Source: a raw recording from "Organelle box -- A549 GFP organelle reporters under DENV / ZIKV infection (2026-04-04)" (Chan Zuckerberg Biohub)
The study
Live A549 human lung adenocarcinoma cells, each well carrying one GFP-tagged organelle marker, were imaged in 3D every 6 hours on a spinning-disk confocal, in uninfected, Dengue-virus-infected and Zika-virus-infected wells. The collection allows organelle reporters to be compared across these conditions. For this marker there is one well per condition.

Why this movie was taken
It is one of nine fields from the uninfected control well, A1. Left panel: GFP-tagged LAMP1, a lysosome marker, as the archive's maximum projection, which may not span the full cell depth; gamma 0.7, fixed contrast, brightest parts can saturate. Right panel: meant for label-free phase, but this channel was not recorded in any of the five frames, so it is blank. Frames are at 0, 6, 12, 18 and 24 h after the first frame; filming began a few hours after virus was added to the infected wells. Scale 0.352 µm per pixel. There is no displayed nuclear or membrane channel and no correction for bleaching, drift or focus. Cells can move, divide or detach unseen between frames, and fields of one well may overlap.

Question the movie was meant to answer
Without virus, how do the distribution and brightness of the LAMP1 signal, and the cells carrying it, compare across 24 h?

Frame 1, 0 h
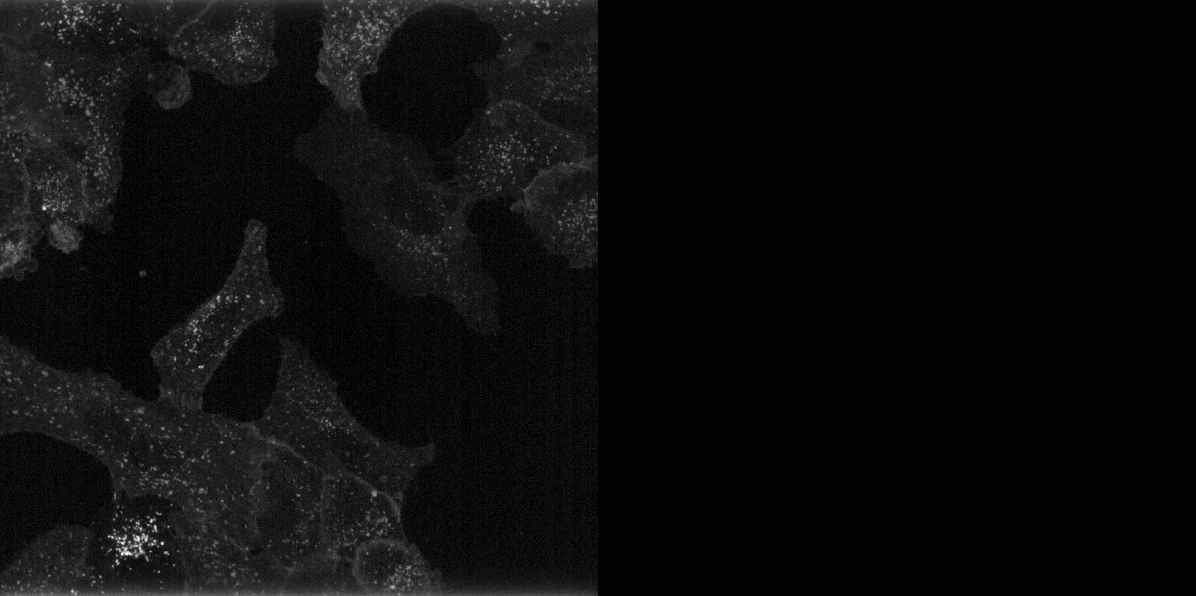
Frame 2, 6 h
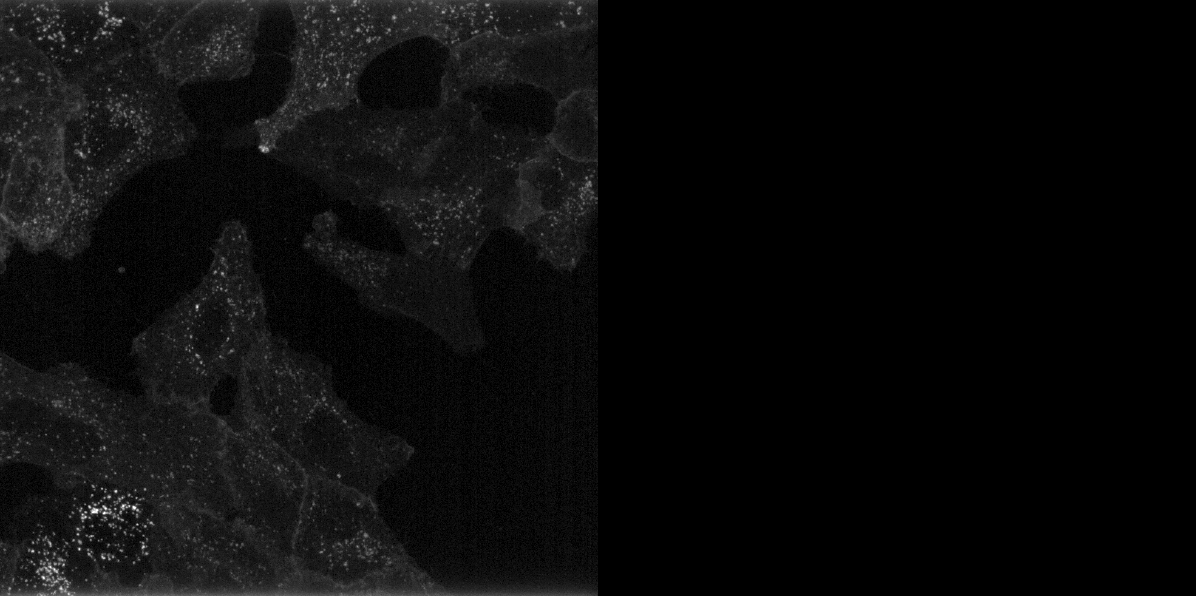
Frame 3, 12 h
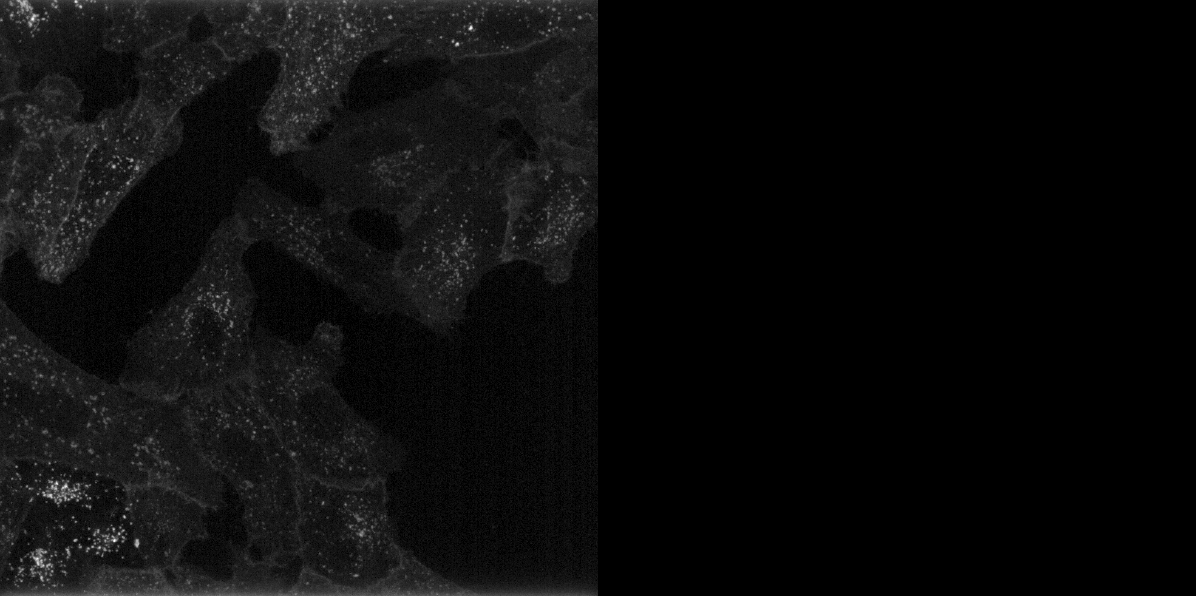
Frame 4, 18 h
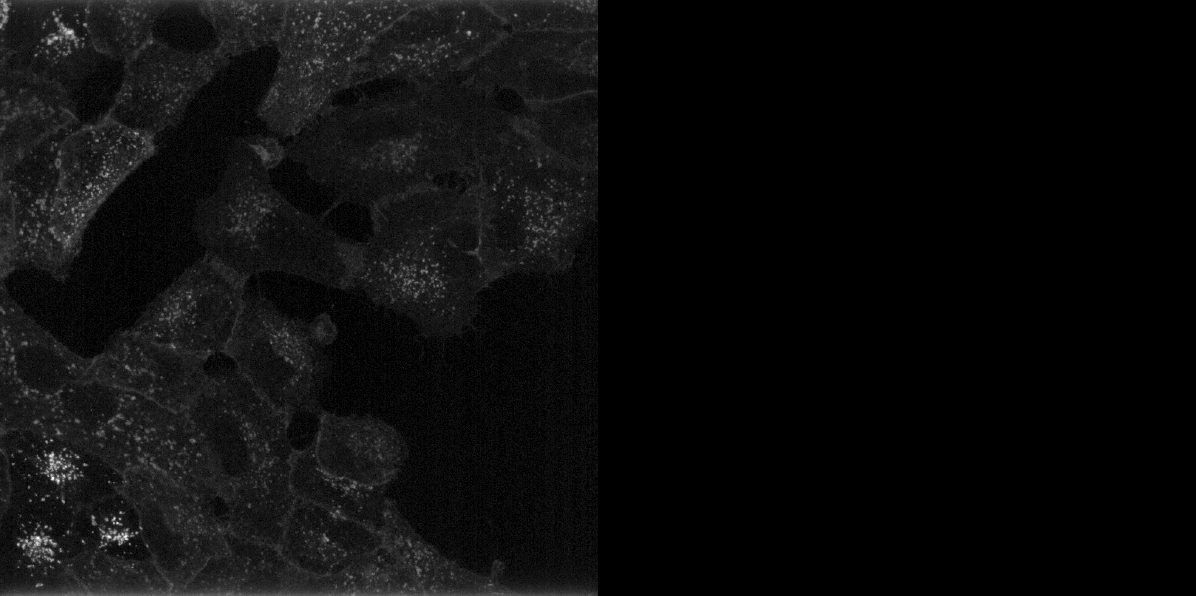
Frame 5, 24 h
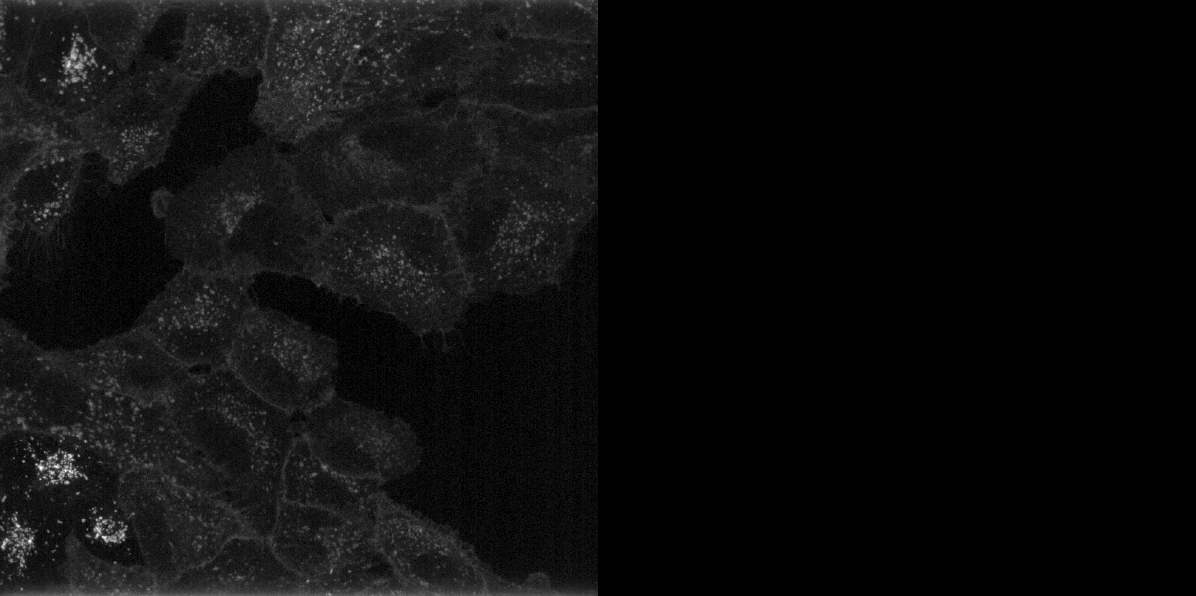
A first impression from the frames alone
A minority of cells combines the brightest LAMP1 puncta with the least haze, and keeps this state for 24 h. Seen: the lower-left bright cells hold dense, very bright puncta in an almost unlabelled cell body, while contacting neighbours in the same medium have dimmer puncta, more haze and LAMP1-outlined borders. No intermediate cells are obvious near them. Known: tagged LAMP1 overexpression usually adds surface and transit signal along with lysosomal signal, so bright puncta with low haze is opposite to simple overexpression. Inference: these cells may deliver LAMP1 to lysosomes unusually completely, may retain old tagged protein after reducing synthesis, or may express little reporter and contain autofluorescent lysosomal material. If a few cells supply the brightest signal, field averages in the infected wells could follow how many such cells were sampled rather than virus.

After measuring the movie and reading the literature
Few cells have bright lysosome dots, darker bodies
In 4 of 6 fields of lung cancer cells meant to carry a glowing lysosome tag, a few cells have brighter dots but a dimmer body than most cells around them, with and without virus; why is untested, and a quirk of the tagged line or natural glow is at least as likely as unusual lysosome biology.

What causes these cells was not tested: no untagged control, spectrum, surface stain or pulse-chase exists, and the record does not say how the line was made. What can be checked is their appearance.

Up to three cells at lower left have dense bright puncta and darker bodies than most cells around them. Ten outlined group-frames were measured across four fields. Puncta were brighter inside in 10 of 10, haze more than 6 px from puncta was lower in 9 of 10, and at more than 9 px in 8 of 10. The exceptions are the upper-left cell at 18 h (both distances) and the lower-left cell at 6 h (>9 px). In the lower-left group puncta have two to three times the surrounding contrast, and haze net of empty ground is about 56-79% of the surroundings. 'Almost unlabelled' is therefore too strong: bodies read 22.7-28.2 against 10.3 for empty ground, overlapping 3 of 5 neighbour low-signal zones. The outlines were chosen by eye.

The state is seen at all five times, but individual cells were not followed across gaps. It appears in 3 of 5 other movies: one uninfected, one Zika, one Dengue. The uninfected_3 punctum comparison is not clean, and the Dengue cell has less total signal than its surroundings. It is not clear in uninfected_8 and only weakly suggested in uninfected_0. It is thus not confined to infected wells. Two separate populations are not shown: window mixtures differ between fields, the pooled distribution is a continuous tail, intermediates are visible, and punctum brightness and haze have no general inverse relation.

Raw-data handling could contribute. The maximum projection may not span cell depth, which can lower haze in one cell or add it from overlapping neighbours; it should not also brighten puncta. Saturation would understate the contrast, and bleaching or drift cannot separate touching cells in one frame.

Simple overexpression is disfavoured by one bright, hazy comparison cell. Retention of old protein is not excluded, since the flux rise from 370 to 635 over 12-24 h is uncontrolled and not uniform. I favour cells without the normal reporter, autofluorescent or variant, at about 60% together; this is inference. Unusually complete LAMP1 delivery is about 7-8%.

In this field the group gives 23-42% of punctum flux from 3-5% of cell area at one threshold, 14-25% at a lower one, so field averages of bright signal could depend on sampling; this was not measured for the infected wells. The nearest paper opened, on A549 LAMP1-NeonGreen, does not describe this in the passages read.

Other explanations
1. Upper tail of ordinary variation in reporter level and lysosome load, no special state (about 12%). For: no gap, visible intermediates. Against: the combination with low haze in 9 of 10 group-frames. 
2. More complete LAMP1 delivery to lysosomes (about 8%). For: low haze, bright lysosome-like puncta. Against: untested, and it also needs more punctal signal. 
3. Old tagged protein kept after reduced synthesis (about 8%). For: low haze. Weakly against: group flux rises 370, 544, 635 from 12 to 24 h; but it fell 411 to 370 from 6 to 12 h, one of three clusters fell from 195 to 177 between 18 and 24 h, the rest of the field went 811, 1024, 884, and focus, frame-edge clipping and identity are uncontrolled. It is not excluded. 
4. Projection or thickness (about 7%): a partial-depth maximum projection can lose haze from a cell or add it from overlapping neighbours. For: projection depth unknown, haze difference moderate. Against: it should not also brighten puncta; repeats at five times. 
5. Lysosome stress or senescence with a normal reporter (about 5%): does not by itself lower haze. 
6. Simple overexpression: disfavoured, from one comparison cell in uninfected_0 with bright puncta and bright haze (5 windows >180, median haze 93).

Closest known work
Nearest opened: PMC8198894 (by keyword), A549 stably expressing LAMP1-NeonGreen. Same cell type and marker; low to middle expression with proper localization; a strongly fluorescent minority (5.68%) is counted only for the LifeAct line. The passages read do not describe LAMP1 cells with bright puncta and low haze, so what is left as new is only that description, without cause. 
PMC13193097 (by keyword): newly made LAMP1 travels via the plasma membrane, and Arl8b loss increases its recycling to the surface, in HeLa; depletion, not natural heterogeneity. 
PMC13102219 (by keyword): overexpressed Rab11 and LAMP1 co-distribute abnormally in HeLa; a different pattern. 
PMC3931630 (by keyword): a tag can be released from luminal lysosomal fusion proteins; different proteins and colour. 
PMC5412314 (by keyword): lipofuscin-like autofluorescence measured with 488 nm excitation in a GFP channel in ARPE-19; different cells. 
PMC7931037 (search listing only): polyclonal lines can be highly variable and unstable.

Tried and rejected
Haze around each spot: confounded by blur and pointing the other way; replaced by haze away from spots and by patches, which also gave contrary readings, reported above. Per-cell segmentation: not attempted for lack of a membrane or nuclear channel; windows used, so a per-cell two-population test is missing. Punctum flux 297 at 6 h to 167 + 91 at 12 h: compatible with division, not proof. Field-overlap test: inconclusive. Virus versus no-virus frequency: not attempted, one well each and few such cells. Blinded choice of cells: not done.

